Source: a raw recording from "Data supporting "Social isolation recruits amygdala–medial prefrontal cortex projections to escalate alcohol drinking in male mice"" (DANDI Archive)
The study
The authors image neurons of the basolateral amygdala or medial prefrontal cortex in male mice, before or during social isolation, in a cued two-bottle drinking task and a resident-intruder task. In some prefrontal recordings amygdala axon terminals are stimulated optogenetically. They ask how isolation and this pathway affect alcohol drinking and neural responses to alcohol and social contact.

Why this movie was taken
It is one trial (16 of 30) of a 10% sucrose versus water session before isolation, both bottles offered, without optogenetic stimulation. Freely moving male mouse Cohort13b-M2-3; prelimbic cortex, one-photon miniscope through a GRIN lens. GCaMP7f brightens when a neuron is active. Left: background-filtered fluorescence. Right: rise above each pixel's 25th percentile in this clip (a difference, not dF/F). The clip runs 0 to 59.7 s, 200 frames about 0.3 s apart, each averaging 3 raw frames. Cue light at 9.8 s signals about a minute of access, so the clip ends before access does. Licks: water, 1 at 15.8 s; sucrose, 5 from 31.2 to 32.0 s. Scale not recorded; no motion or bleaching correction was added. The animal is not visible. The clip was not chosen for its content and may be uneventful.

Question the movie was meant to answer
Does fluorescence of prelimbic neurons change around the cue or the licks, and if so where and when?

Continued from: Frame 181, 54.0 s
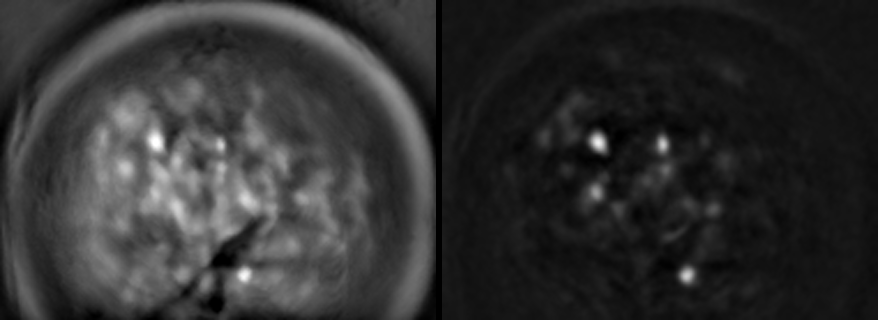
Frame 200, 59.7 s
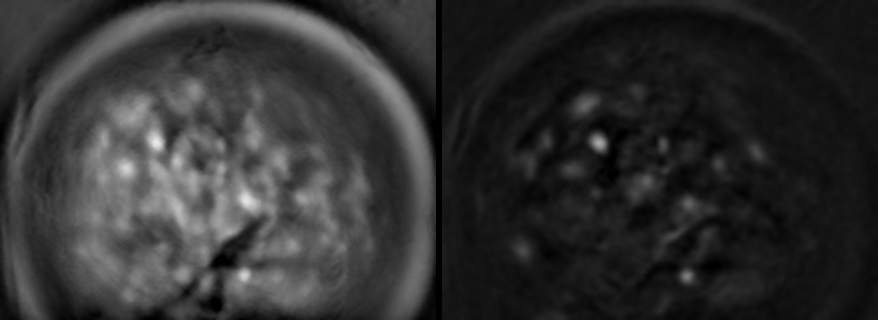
Prelimbic firing winds down in the strongest neurons and passes to weaker, scattered sources 22 to 28 s after the last sucrose lick. The upper lobe of the two-lobed source brightens again by 54.9 s while the lower lobe fades, as expected of two adjoining neurons. Their triangular neighbour rises modestly by 55.8 s, and all three are faint by 57.0 s. The lower-vessel cell peaks near 54.3-54.6 s and declines over about 5 s, as slowly as it did from the start of the recording; slow clearance or tapering spikes could explain both. The pear-shaped neuron fires again near 55.2-55.5 s, then dims but stays strongest. The central neuron adds a smaller burst at 57.0-57.3 s and is almost gone by 59.7 s.

The small cell beside the vessel tip, active near 6.6 and 11.4 s, re-brightens by 57.6 s and then eases, while the vessel-tip neuron itself stays quiet. A broad source beside the pear-shaped cell, an outer-edge cell and later an upper one appear. Vessel-margin changes at 57.0 and 59.7 s make the most diffuse patches doubtful.

Across this trial, prelimbic cells took turns before and after cue and licks, many more than once, without a population-wide response. The neuron that rose with the first sucrose lick is the best-timed candidate, but its site was also active before the water lick and without licks.

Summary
Prelimbic pyramidal neurons combine cortical, thalamic and amygdala input under local inhibition. When they spike, calcium binds GCaMP7f, which brightens fast and fades over seconds, so the signal reports recent firing. Here activity stayed sparse and passed between small sets of cells for the whole minute, many firing more than once. Two compact neurons flanking the vessel were already bright and declining at 0 s, and other cells took over from 3 to 9.3 s, before the cue. After the cue (9.8 s) and the water lick (15.8 s), this turnover continued. Several cells started almost together at 20.1-20.7 s and 45.6-46.2 s, then diverged. A large soma rose from 25.2 s, peaked near 28 s and was still very bright when an adjacent source began to rise with the first sucrose lick (31.2 s). The pear-shaped neuron held a plateau from 47.4 to 48.9 s, then declined. Steep rises fit bursts; slow declines fit calcium clearance, probably with tapering spikes.

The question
This movie answers the question partly. No rise across many neurons follows the cue, the water lick or the sucrose bout: six, six and three sources start rising in the following 2 s, against a median of five. In another mouse of this dataset, a long sucrose bout raised the mean cell signal by about half, so such a change can be seen; a uniform neuropil rise would be filtered out. In rats, about half of medial prefrontal neurons change firing around reward or licking (PMC3622888), but five licks are a weak test. Individual neurons do change near the events: cells beside the vessel tip and across the field at 10.8-12.3 s, one soma from 16.2 s, and the source beside the large soma from 31.2 s. This last is the best timed, yet activity at its site also rises at 15.0 s, before the water lick, and near 50 and 54 s without licks. The large soma's activity before contact could be anticipatory. One trial with unseen behaviour cannot separate responses from turnover.

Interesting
First, neurons differ in how long they stay active. The central neuron's signal falls with a time constant near 3 s, whereas the large compact and large soma take 8-9 s, and the pear-shaped cell holds a true plateau. This could mean sustained recurrent drive or different calcium buffering. The difference is clear, since it persists in unsaturated parts of the signal; its cause is uncertain. Compare event durations per cell across 30 trials, and record spikes from such cells.

Second, separated cells started together near 20.7 and 46 s, then diverged. Brief shared input could recruit them, but the number of joint onsets is no greater than when each cell's timing is shuffled, so chance is a fair explanation. Measured whole-field shifts were very small, though out-of-plane movement remains possible. Test coincidence over all trials, alongside head acceleration and video.

Third, some neurons fire again and again. The central neuron bursts near 6, 8, 14, 40, 46-49, 53 and 57 s, and the compact cell beside the lower vessel, bright at 0 s, returns at 53-59.7 s. The central and vessel-tip cells rise together near 6 and 46 s, more tightly than shifted timing predicts. Return at the same site is convincing; a recurring ensemble is a guess, because the pairs were picked after the fact and overlapping background can correlate nearby cells (PMC5871355). Demix the sources and test repeated co-activity across trials.

